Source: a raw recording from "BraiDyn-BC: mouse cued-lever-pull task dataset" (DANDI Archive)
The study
25 water-restricted, head-fixed mice were trained over 15 sessions to pull a lever after a tone for water while the dorsal cortex was imaged; they were also imaged at rest and, after training, under anaesthesia with sensory stimulation. The collection was made to relate cortex-wide activity to movement and learning.

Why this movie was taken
It is one of many recordings, not chosen for its content: awake rest after training day 1, female VGluT1-Cre::Ai162 mouse, 117 days old, satiated. No tones or rewards; lever free to pull. GCaMP6s in excitatory neurons reports population calcium through the intact skull. Olfactory bulbs top, visual cortex bottom, left hemisphere left (picture may be rotated or mirrored). Left panel: blue-excited fluorescence, fixed contrast. Right panel: blue minus violet dF/F (reduces blood-flow signals; some remain on vessels), against each pixel's 25th percentile in this clip, -9.8% (black) to +30.2% (white). Excerpt of 59.4 s, 199 frames about 0.3 s apart, each averaging 9 raw frames, so faster changes are blurred. Scale not recorded. Lever pulls: 25.0-25.4, 39.3, 42.7, 50.5-50.8 s; licks: 25.2-25.4, 50.7-50.8 s. Body movement (2 s means; session average 1) reached 1.0 or more at 24-26, 38-42 and 50-52 s.

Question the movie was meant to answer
How does activity across the dorsal cortex vary at rest, and does it relate to spontaneous movements?

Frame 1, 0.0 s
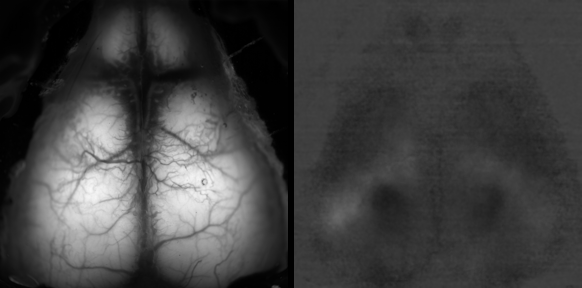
The system is the dorsal neocortex of an awake, resting mouse, with the olfactory bulbs in front, then frontal and motor cortex, somatosensory cortex, and retrosplenial and visual cortex behind. Excitatory VGluT1-lineage neurons carry GCaMP6s, so each pixel pools calcium from many cell bodies, dendrites and axons, and a brightening reports more spiking and synaptic drive in that patch. Callosal and thalamic connections usually make matching areas of the two hemispheres rise and fall together. Known from other work, spontaneous movement and arousal recruit much of this sheet. With no tones or rewards, this recording asks how much activity varies internally and how much accompanies self-initiated pulls, licks and body movement.

At the start the cortex is mostly quiet: most areas sit near or slightly below their low reference level, and no movement is logged yet. Activity is not uniform, though. Paired posteromedial patches, probably hindlimb and trunk somatosensory cortex where it borders posterior parietal cortex, are the least active, about 3–5% below reference, while an oblique band in front of and lateral to them, probably other somatosensory cortex, is modestly raised, most strongly at its lateral end in the left hemisphere. The rough mirror symmetry argues for coordinated bilateral activity, with a left bias. Residual blood-volume signal could contribute to the broad dips.

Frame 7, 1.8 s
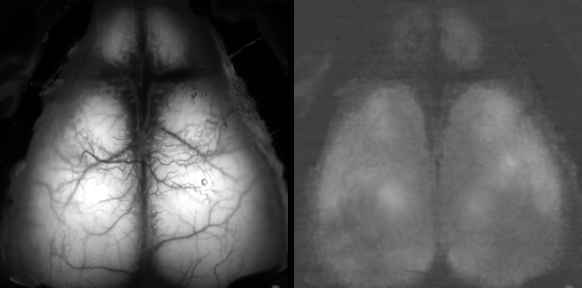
The cortex leaves its quiet state in two steps. First, paired posterolateral patches, probably barrel or neighbouring somatosensory cortex, switch on together with weaker medial frontal patches by 0.3 s, then fade as anterolateral cortex dips. Whisker sensory and motor areas are reciprocally connected, so this may be a brief whisker-related event. From 0.9 s a second, larger wave recruits the anterolateral rim, grows in frontal motor and lateral sensory cortex through 1.5 s, and spreads over nearly all the cortex by 1.8 s. The paired posterior patches, previously the least active, now stand out, more strongly on the left. They could be trunk or hindlimb somatosensory cortex rather than visual cortex.

This front-to-back order suggests an arousal rise or small face or body movement. No pull or lick is logged and mean movement stays below 1.0, so the trigger is unresolved. The right olfactory bulb also brightens, perhaps with sniffing, though residual blood-flow signal could contribute.

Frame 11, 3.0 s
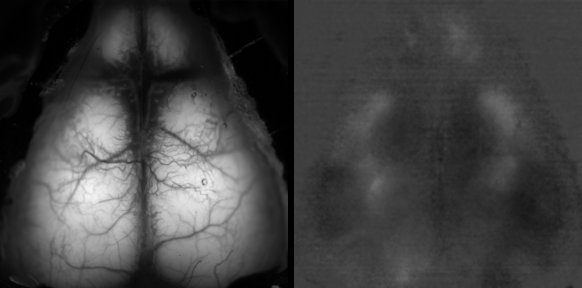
The cortex-wide wave collapses into somatosensory cortex and then gives way to a smaller frontal event. By 2.1 s frontal and most posterior areas have dropped, while an oblique band in each hemisphere stays active or strengthens. It is strongest posteromedially on the left and anterolaterally on the right. The posterior patch joins this band, supporting trunk or hindlimb somatosensory cortex, with forelimb cortex probably at the lateral end. Limb or postural feedback could sustain it, but no pull or lick is logged. The olfactory bulbs peak at 2.1 s, then fade.

The band shrinks through 2.7 s. By 3.0 s paired anterolateral frontal patches, probably orofacial or anterolateral motor cortex, have risen again while medial frontal and posterolateral, probably barrel, cortex falls below reference. This opposite change suggests areas are switching rather than following one global arousal level. The dips may reflect reduced recurrent drive, though delayed blood-volume absorption could deepen them.

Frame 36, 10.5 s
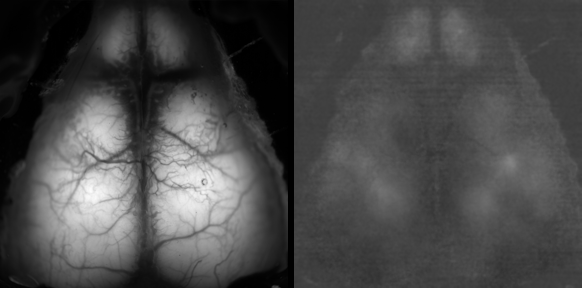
The resting cortex keeps switching between bilateral networks instead of settling, with no logged pull or lick and mean movement below 1.0. At 3.6 s the barrel–medial frontal pair flickers on alone; by 4.2 s midline posterior cortex, probably retrosplenial, leads a weak, widespread rise, and at 4.8 s anterolateral frontal cortex is active while the body patches are deeply low. By 5.4 s lateral patches, probably barrel cortex, and frontal motor areas are active together, and by 6.6 s activity covers most of the frontal and lateral cortex. Frontal cortex then falls below reference anterolaterally while the barrel patches persist. At 9.3 s these are modestly raised with medial frontal cortex as visual and medial posterior areas dip by up to 7%. This recurring pairing strengthens the earlier whisker sensory-motor interpretation, though whisking itself is not recorded.

The paired posteromedial patches stay low until 9.3 s, then switch on within 0.3 s during a broad rise at 9.6 s that also lifts the posterior dip. By 9.9 s they dominate with the oblique band, strongest toward probable right forelimb cortex, and by 10.2 s barrel activity has gone. That alternation fits switching between whisker and body representations. The olfactory bulbs are brightest at 10.2–10.5 s, when the band is already fading, possibly with sniffing.

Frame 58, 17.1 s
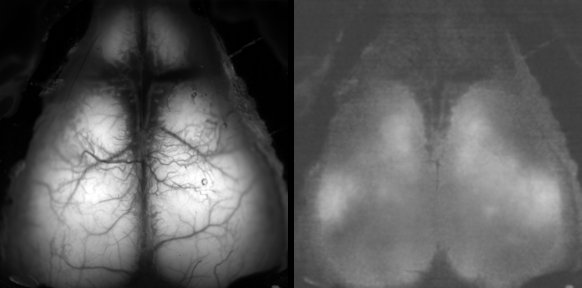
The resting cortex runs through distinct bilateral network states in about 6 s, without a logged pull or lick and with mean movement below 1.0. Nearly all areas, barrel cortex included, fall below reference at 11.1–11.4 s. Barrel patches re-emerge alone by 11.7 s and at 12.0 s jump to 16–20% together with paired medial frontal cortex, probably whisker motor; by 12.6 s the pair stands out against an otherwise quiet sheet but is already fading. By 13.8 s it has given way to retrosplenial, parietal and visual cortex, with a left-biased posteromedial patch, while anterolateral frontal cortex sits at reference. Activity then moves forward through the limb band at 14.1–14.4 s, and at 15.0–15.3 s anterolateral frontal and adjoining lateral sensory cortex, probably orofacial and forelimb, dominate at about 20% while posterior activity drops.

After a broad rise at 16.2–16.5 s, the barrel–medial frontal pair returns at 17.1 s on top of a background raised across nearly all the cortex except its anterolateral rim. About half of that background comes from the blood-flow correction, but the pair itself is clear. The same motif appearing with low and high background suggests specific cortico-cortical loops operate partly independently of global drive, which probably reflects neuromodulatory arousal. Unrecorded whisking or internally generated activity could trigger it.

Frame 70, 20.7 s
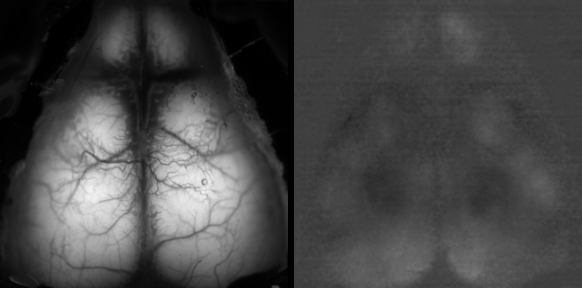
The whisker-related pair sharpens and then hands activity to a broader anterolateral network, before the cortex falls quiet. At 17.7–18.0 s barrel and medial frontal patches peak together in both hemispheres, at about 20% and 16%, above a raised background. By 18.3 s posterior cortex has dropped to or below reference while a continuous bilateral band runs from frontal motor to lateral sensory cortex, probably orofacial and forelimb. So fast a posterior fall, given slow GCaMP6s decay, suggests a sharp, shared loss of firing, though residual blood signal could deepen it.

The band spreads into an arch by 19.5 s that takes in lateral cortex again, yet the paired posteromedial patches stay low, as if body representations were left out. At 19.8 s the anterolateral cortex peaks again at about 20% and nearly the whole sheet briefly joins it, body patches included. By 20.1 s the arch is fading; by 20.7 s the body patches dip again, leaving weak visual–retrosplenial activity, a right barrel remnant and a brighter right olfactory bulb, perhaps from sniffing. With no pull or lick and movement below average, unrecorded facial movement or internal switching remains possible.

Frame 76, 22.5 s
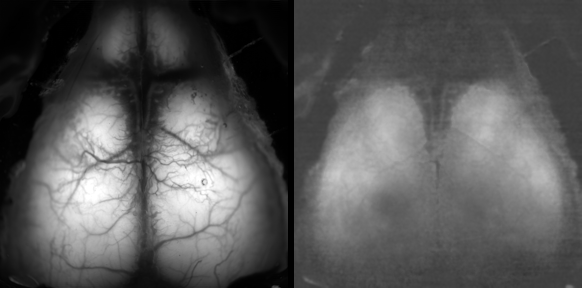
The cortex falls into a brief, near-global quiet, then launches the most abrupt wave so far. By 21.0 s the barrel–frontal motor pair is active again, first stronger on the right; by 21.3 s the left barrel patch dominates, so the hemispheres share the motif but not its amplitude. The olfactory bulbs remain weakly raised, then fade. The pair narrows and collapses by 21.9 s, leaving most areas at or below reference, lowest in medial somatosensory cortex on both sides.

At 22.2 s frontal motor and lateral sensory areas rise while visual and retrosplenial cortex dips; 0.3 s later nearly the whole sheet is raised by about 9%, most strongly frontally and laterally at 14–18%, with the left posteromedial patch lagging. It is no larger than the rises at 16–20 s, but it builds faster. This probably reflects an arousal surge or facial or postural movement. It comes 2.5 s before the first logged pull, and mean movement is still below 1.0, so it could be preparatory, but that is unproven. The bulbs hardly join and the image stays still, so the rise belongs to the cortex rather than to motion or a lamp change.

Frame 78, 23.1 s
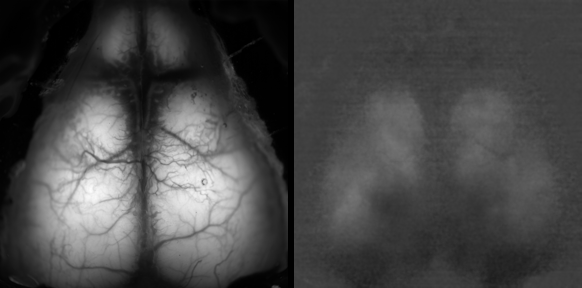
The cortex-wide wave spreads backward, then collapses to the familiar barrel–frontal motor motif. By 22.8 s visual and retrosplenial cortex have risen toward the already active frontal and lateral areas, making the sheet more uniform, with only the left posteromedial patch still clearly lagging. By 23.1 s nearly everything has dropped: both frontal motor areas and the barrel patches, the left one stronger, stay modestly raised, while posteromedial somatosensory and posterior visual cortex fall to or below reference.

This is the fastest shared loss of signal yet, about 8% of baseline across the cortex in 0.3 s. Roughly a third of it is the violet signal rebounding, so the blood-flow correction sharpens the fall; the rest is a real drop in blue-excited fluorescence, and probably marks an abrupt, shared end of firing. The raw frontal and barrel rise had already begun to shrink at 22.8 s, so part of the late uniformity also comes from the correction. The remaining pattern suggests whisker sensory-motor loops outlasting a brief shared rise. No pull or lick is logged, but a small unrecorded movement could explain the rise.

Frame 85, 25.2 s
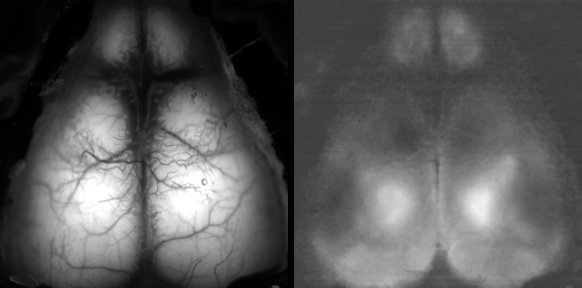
The cortex switches from its frontal–barrel pattern to a posterior body-related state as the first logged pull occurs. Another frontal–lateral wave at 23.4 s shrinks to a weak left barrel remnant by 24.0 s, so the 22.5 s wave now looks less like preparation for the pull. At 24.3 s a last, weaker frontal rise includes the first focal activity in the right posteromedial patch. By 24.6 s both patches, until now mostly left out, light up with retrosplenial and visual cortex, the right leading. They exceed 20% by 25.2 s as medial frontal cortex falls, and the right patch extends obliquely toward probable forelimb cortex.

Because the patches rise about 0.4–0.7 s before the pull, within the 24–26 s of above-average movement, they probably report hindlimb and trunk feedback from a postural adjustment, though a motor-related command signal is possible. This strengthens their identification as somatosensory cortex. Visual–retrosplenial recruitment fits movement-linked arousal, and the olfactory bulbs, rising from 24.9 s, may reflect sniffing. Midline vessel edges suggest slight motion or residual blood signal, but cannot easily explain such focal, growing patches.

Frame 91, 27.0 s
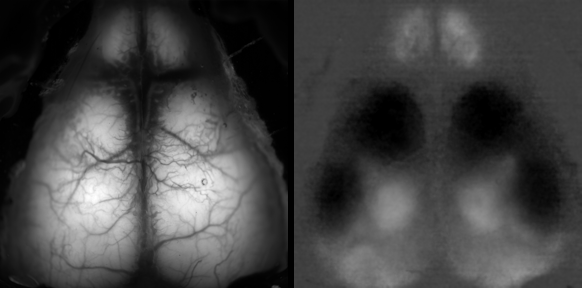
The body-related response peaks just after the pull and lick, then subsides as the frontal–barrel network becomes strongly suppressed. Both posteromedial somatosensory patches reach the display ceiling by 25.8 s; the right starts falling first, while the left holds through 26.4 s. Visual cortex and the olfactory bulbs peak at about the same time, fitting movement-linked arousal and possibly sniffing. Small lateral patches in front of the barrel areas appear at 25.5–26.1 s, clearest on the left, possibly mouth or face feedback from the lick.

The patches then fade over about a second, as expected if firing drops and GCaMP6s calcium decays. Meanwhile medial frontal and barrel areas darken together, and the frontal dip spreads laterally until both approach the display floor at 27.0 s. The same pairing, now with opposite sign, suggests that whisker sensory-motor circuits lose shared drive, perhaps through inhibition or reduced thalamic input. In other mice, anterior lateral frontal cortex fluctuates strongly at rest and much less during locomotion (PMC10592480), so movement may end a resting mode. More than half of the dip is a fall in blue-excited fluorescence; the rest is a brightening under violet light. That points to less blood in the suppressed areas, as expected where activity falls, rather than to a blood-volume rise, although the subtraction may exaggerate the depth.

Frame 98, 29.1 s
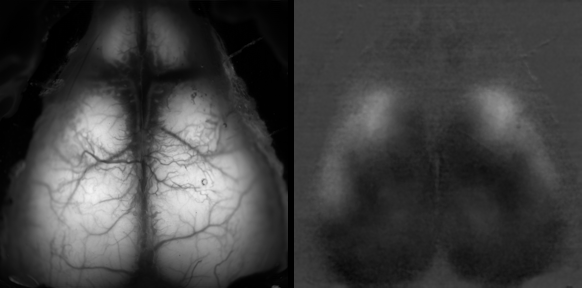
The post-movement suppression ends abruptly, and activity returns in the networks that had been silenced. Through 27.9 s frontal motor and barrel cortex stay at or near the display floor and become linked by a darkened lateral strip, while the posteromedial body patches, visual cortex and olfactory bulbs fade. By 28.2 s the body response is gone; the frontal dip is shrinking at its anterolateral edge, but the barrel dip is still deep and clears later. By 28.8 s nearly the whole sheet is close to reference, with anterolateral frontal cortex already slightly raised.

At 29.1 s that frontal patch and the lateral sensory rim are active in both hemispheres, while medial somatosensory and visual cortex fall below reference. This probably reflects release from inhibition or returning thalamic drive to orofacial sensory-motor circuits. The recovery takes about 0.6 s and appears in the blue-excited fluorescence while the violet signal is still bright, so it comes from calcium and not from blood volume returning to normal. No pull or lick is logged, and mean movement is below 1.0.

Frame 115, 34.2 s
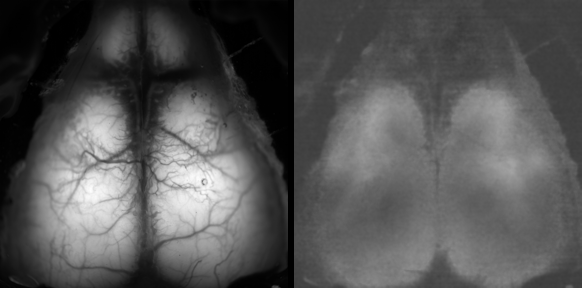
The cortex recovers in anterolateral pulses rather than all at once, then launches another frontal–lateral wave that becomes cortex-wide. The anterolateral activity of 29.1 s lasts through 29.4 s, fades by 30.0 s, and returns at 30.3–30.6 s and 31.5 s at about 8–10%, so orofacial circuits switch on repeatedly while the rest stays low. Somatosensory cortex remains at or below reference through 31.8 s, with the dip larger on the right, while retrosplenial cortex is already slightly raised. At 32.1 s nearly the whole sheet dips by about 5%, without any logged movement. By 32.4 s most areas are near reference, and the barrel–medial frontal pair weakly reappears.

At 33.3 s a strong bilateral arch joins frontal motor and lateral sensory cortex, probably orofacial and forelimb areas; by 34.2 s nearly the whole sheet is raised, with the posteromedial body patches lagging. This repeats the 22.5 s sequence, suggesting that a shared arousal drive or small facial movement follows regional recruitment. The next logged pull is five seconds away, so preparation is unlikely. At 34.2 s the raw fluorescence is raised clearly only in anterolateral and visual cortex, so most of the uniform rise comes from the blood-flow correction; the preceding arch is the firmer neuronal event.

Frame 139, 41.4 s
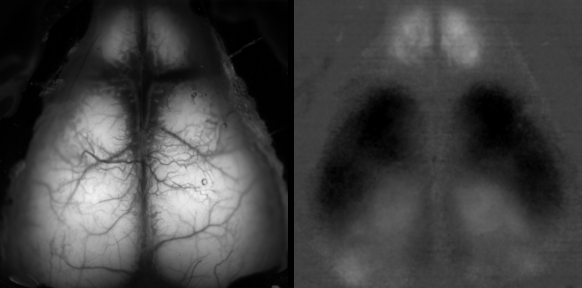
The second logged pull repeats the first one's sequence: bilateral body-area activation, then deep frontal–barrel suppression. Beforehand, the frontal–lateral wave peaks near 20% at 34.5–34.8 s and retreats to a weaker arch by 35.4 s. By 36.6 s activity has moved to barrel, visual and midline cortex while anterolateral frontal cortex dips; at 37.8 s the reverse holds, with anterolateral and visual cortex modestly raised and barrel cortex low. The left-biased barrel–medial frontal pair returns at 39.0 s, just before the pull, with the posteromedial patches still low.

The patches rise in the 0.3 s that contains the pull and peak at about 27% by 39.9 s, with visual cortex and the olfactory bulbs strongly active during above-average movement. Because they were not yet raised just before this pull, postural feedback now seems likelier than a consistent preparatory command. No lick is logged, so licking is not needed for the response, nor for the weak patches that again appear in front of barrel cortex.

Frontal and barrel areas fall toward reference by 40.2 s and approach the display floor by 41.4 s as the body response fades and the bulbs stay active. This recurrence suggests movement-linked withdrawal of shared drive. Violet brightening in the suppressed areas by 41.4 s argues against rising blood volume as the cause.

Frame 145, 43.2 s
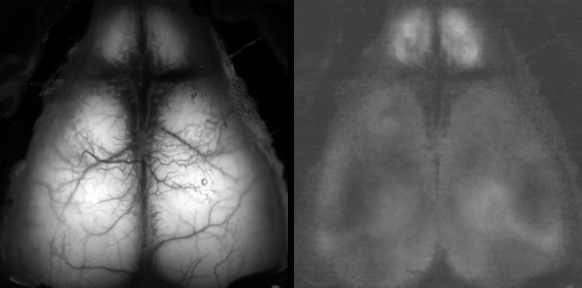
The frontal–barrel suppression deepens, then breaks almost at once as the third pull begins. By 42.3 s frontal, lateral and anterior somatosensory cortex have merged into one bilateral low region at the display floor, while the body patches and visual cortex fade, so shared drive probably drops well beyond the whisker circuit. In the 0.3 s that contains the 42.7 s pull, most areas return to near reference, anterolateral cortex ahead of medial somatosensory cortex. At 42.9 s nearly the whole sheet is raised. The right-biased posteromedial patch is strongest, probably reporting limb or trunk feedback, and barrel cortex is raised less.

This rebound is too abrupt for blood-volume recovery: the blue-excited fluorescence jumps by more than 10% while the violet signal barely moves, and the image does not shift. It suggests synchronized release from inhibition or returning thalamic drive. The olfactory bulbs fall just as cortex recovers, then brighten strongly, perhaps with sniffing. The suppression left from the second pull lasts until the third begins, so pull-related drive may help end it, or suppression and pull may both follow from the same bout of movement.

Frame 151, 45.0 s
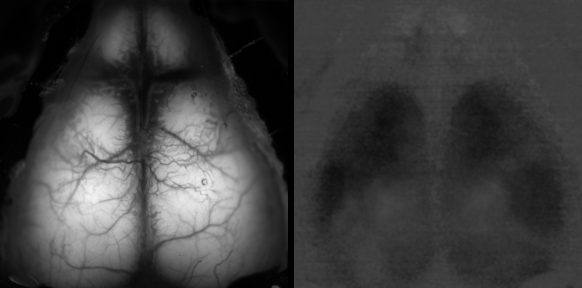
The third pull is followed by a weaker version of the familiar pattern: body areas activate while the frontal–barrel network is suppressed. By 43.5 s the cortex-wide rebound has collapsed, sparing the right posteromedial patch. The left patch joins by 43.8 s, and both peak near 44.1 s at about 14%, half the size seen at the first two pulls, with visual cortex, the right patch extending obliquely toward probable forelimb cortex. Barrel and medial frontal cortex are already dipping focally as the patches grow, then deepen at 44.4 s to only about half the earlier depth. This overlap suggests redistribution of drive or inhibition rather than a delayed vascular effect, since the violet signal in the dipping areas stays near its usual level when they first appear and then brightens.

A separate focus in left visual cortex at 44.1–44.4 s may reflect visual input or an eye movement, neither recorded. By 45.0 s the body response has nearly gone and suppression joins frontal and lateral cortex, while the olfactory bulbs have faded. Mean movement is below 1.0 and no lick is logged, so a large body movement is not required; the smaller response fits a smaller movement. Suppression has now followed all three pulls.

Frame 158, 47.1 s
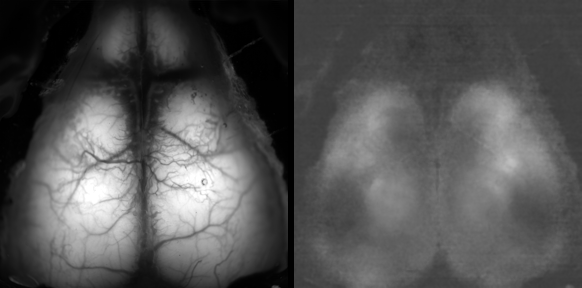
The post-pull suppression peaks and lifts, then the cortex launches another frontal–lateral wave, this time with barrel cortex held back. At 45.3 s frontal and barrel areas reach about 7% below reference, shallower than after the first two pulls, while paired visual patches rise, so posterior cortex is not sharing the loss of drive. By 45.6 s the frontal dip is shrinking ahead of the barrel dip, as after the first pull. At 45.9 s suppression breaks in a broad, weak rise in which the body patches are briefly active again. By 46.2 s most areas are near reference, and lateral sensory cortex is modestly active, more on the right, before weakening.

At 46.8 s a bilateral frontal-to-lateral band, probably orofacial and forelimb cortex, switches on as barrel cortex dips again. By 47.1 s the rise reaches visual cortex and the posteromedial patches, with a bright focus in probable right forelimb or mouth cortex. The barrel dip therefore looks like renewed withdrawal of drive or local inhibition rather than slow vascular recovery. An unrecorded facial or forelimb movement could be the trigger; no pull or lick is logged, and the olfactory bulbs stay low.

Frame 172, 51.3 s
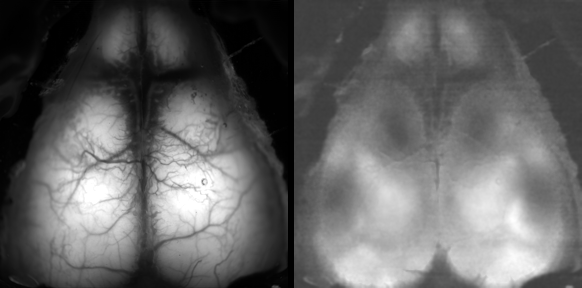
The fourth pull, now with a lick, again shifts the cortex from a frontal–barrel state to a body–visual one. At 47.7 s the frontal–lateral band outlasts the loss of posterior activity and stays active through 48.3 s, so the preceding wave was brief behind and sustained in front. Barrel cortex joins at 48.6 s; by 49.2 s barrel and frontal areas are active together while the posteromedial patches, especially the right, dip; at 49.8 s barrel and near-midline frontal activity persists as the patches recover.

The body patches rise further in the 0.3 s that spans pull onset at 50.5 s, and by 51.0–51.3 s they reach about 25% along with visual cortex and the olfactory bulbs, fitting postural feedback and arousal during above-average movement. A bright focus at the right patch's lateral border may be parietal or rostrolateral visual cortex. Barrel and medial frontal areas stand out as dips but stay slightly above reference, so they lose activity relative to a general rise to which the blood-flow correction contributes. The opposition begins with the body response, and its focal shape argues against delayed blood volume alone.

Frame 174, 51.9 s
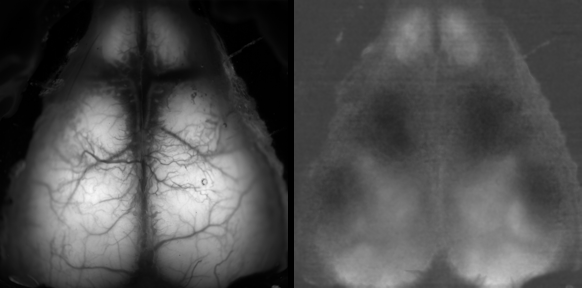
The fourth pull's body response subsides while frontal–barrel suppression begins, as after the earlier pulls but more weakly. By 51.6 s medial frontal cortex is slightly below reference and barrel cortex near it, and by 51.9 s the frontal dip has widened laterally in both hemispheres. Both body patches fade to about half, while the focus at the right patch's lateral border is still bright at 51.6 s before weakening. Visual cortex and the olfactory bulbs hold up better, so posterior and olfactory activity outlasts the body response, probably through lingering arousal and perhaps sniffing.

The sharpest loss, by 51.6 s, spans nearly the whole sheet. It is mostly a drop in blue-excited fluorescence, without matching image motion, so it probably marks a shared fall in firing followed by slower GCaMP6s decay. The dips' focal, bilateral growth suggests withdrawn thalamic or recurrent drive, or local inhibition. Unlike after the first pull, violet light is still dimmed over the cortex, consistent with raised blood volume; the uncorrected fall in barrel and frontal cortex is therefore larger than the 1–3% dip left after correction, and its true depth is uncertain.

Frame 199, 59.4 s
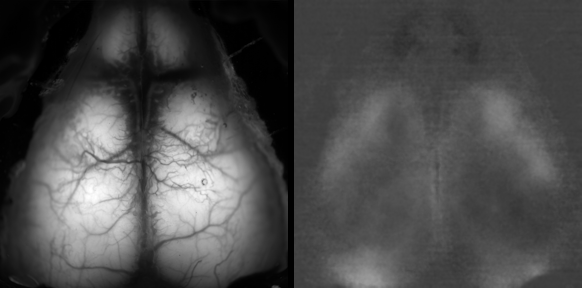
The fourth pull's suppression runs its full course, and the resting cortex then resumes switching between bilateral networks. By 53.1 s anterolateral frontal and barrel areas are lowest, only about 4–7% below reference, and join laterally, while the olfactory bulbs fade and the body patches remain weakly raised. The rebound comes at 53.7 s, first strongest anterolaterally; by 54.3 s most areas are near reference, with frontal cortex slightly raised. The circuit that had been suppressed then becomes active: barrel with medial frontal cortex reaches about 13% at 55.2–55.5 s, and at 55.8 s it stands alone as anterolateral cortex dips. This fits restored recurrent or thalamic drive, possibly with rebound excitability.

A uniform rise at 56.4 s comes mostly from the blood-flow correction. Weak medial somatosensory activity follows at 57.0 s, then visual patches at 58.2 s as retrosplenial cortex dips. Frontal and lateral cortex switch on at 58.8 s, and by 59.4 s the anterolateral orofacial–forelimb band is active with left-biased visual cortex, without logged pulls or licks and with below-average mean movement.

Across this clip, all four pulls are accompanied by body-area activation and followed by frontal–barrel suppression, which is deep after the first two and weaker after the last two. The first body response starts before its pull, and much of the variation occurs without logged movement. Unrecorded facial movements prevent calling it purely internal.

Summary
The awake cortex behaves as coupled bilateral networks of excitatory neurons, probably linked by callosal, cortico-cortical and thalamic connections; matching areas of the two hemispheres track each other closely (correlation 0.94–0.99). From a mostly quiet start, it switches within a second or less among three recurring states: barrel with medial frontal cortex (12.0, 17.7, 55.2 s), an anterolateral frontal-to-lateral arch, probably orofacial and forelimb (15.3, 33.3, 59.4 s), and posterior visual–retrosplenial activity (13.8 s). Brief near-global rises (22.5, 34.2 s) and quiet periods (11.4, 21.9, 32.1 s) interrupt them.

Around pulls, paired posteromedial patches, probably hindlimb and trunk somatosensory cortex, become active with visual cortex (25.2–25.8, 39.9, 44.1, 51.3 s). Frontal and barrel cortex then fall below reference, to the display floor after the first two pulls (27.9, 42.3 s) and about half as far or slightly more after the last two (45.3, 53.1 s), and recover roughly one second after the body response fades. The patches rose 0.4–0.7 s before the first pull, and suppression outlasted the second until the third, so the pulls did not always come first. The sheet then resumes switching.

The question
The movie answers partly. Resting activity clearly varies by network: 20.7 s is nearly quiet, whereas 59.4 s shows a bilateral arch, neither with logged movement. The body patches also reach 10–15% without a pull (1.8, 9.9, 14.1, 16.5, 47.4 s). Movement relates to activity too: all four pulls are accompanied by the body–visual response and followed by frontal–barrel suppression. Three pulls fall in above-average movement; the 42.7 s pull does not and gives the smallest body response, so large body movement is not required but may set the size. Two pulls lacked logged licks.

In another rest recording of the same mouse, one day earlier, the same sequence accompanies body movement without a logged pull, so it probably belongs to movement in general rather than to pulling. In a second mouse at rest, body and barrel areas mostly rise and fall together, so the clean opposition may not be general.

Four pulls, two of them close together, cannot establish cause or timing, and 0.3 s averaging obscures onset. Unrecorded whisking, facial movement and sniffing could explain many "rest" events. Image motion is negligible here, but the blood-flow correction makes up much of the most uniform cortex-wide rises and part of the deepest dips.

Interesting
First, frontal motor and barrel cortex lose activity while body areas gain it or about a second later. This could be withdrawn thalamic drive, local inhibition or the end of a resting mode: in other mice, anterior lateral frontal cortex fluctuates strongly at rest and much less during locomotion (PMC10592480). After the first three pulls the suppressed areas brighten under violet light, which suggests less blood there, not more. I am fairly confident of the pattern, but not of its mechanism or true depth. Laminar recordings with whisker video, separate violet traces and GFP control mice would test it.

Second, the barrel–medial frontal pair (correlation about 0.9) appears against both low (12.6 s) and high (17.1 s) background activity, suggesting a whisker loop partly independent of global arousal. Whisker motor cortex is known for dense input from barrel cortex (PMC5196025). Confidence is moderate, since areas were placed by position. Sensory mapping, pupil and whisker tracking, and silencing one node would test this.

Third, the olfactory bulbs brighten around pulls and remain active as frontal cortex darkens (27.0, 42.0 s). Sniffing or arousal could drive bulb output neurons, if they express the sensor. The rise is present in the blue-excited fluorescence before correction, so it is not created by the blood-flow subtraction; confidence in its cause is low to moderate. Respiration recording, nostril occlusion and histology would help.

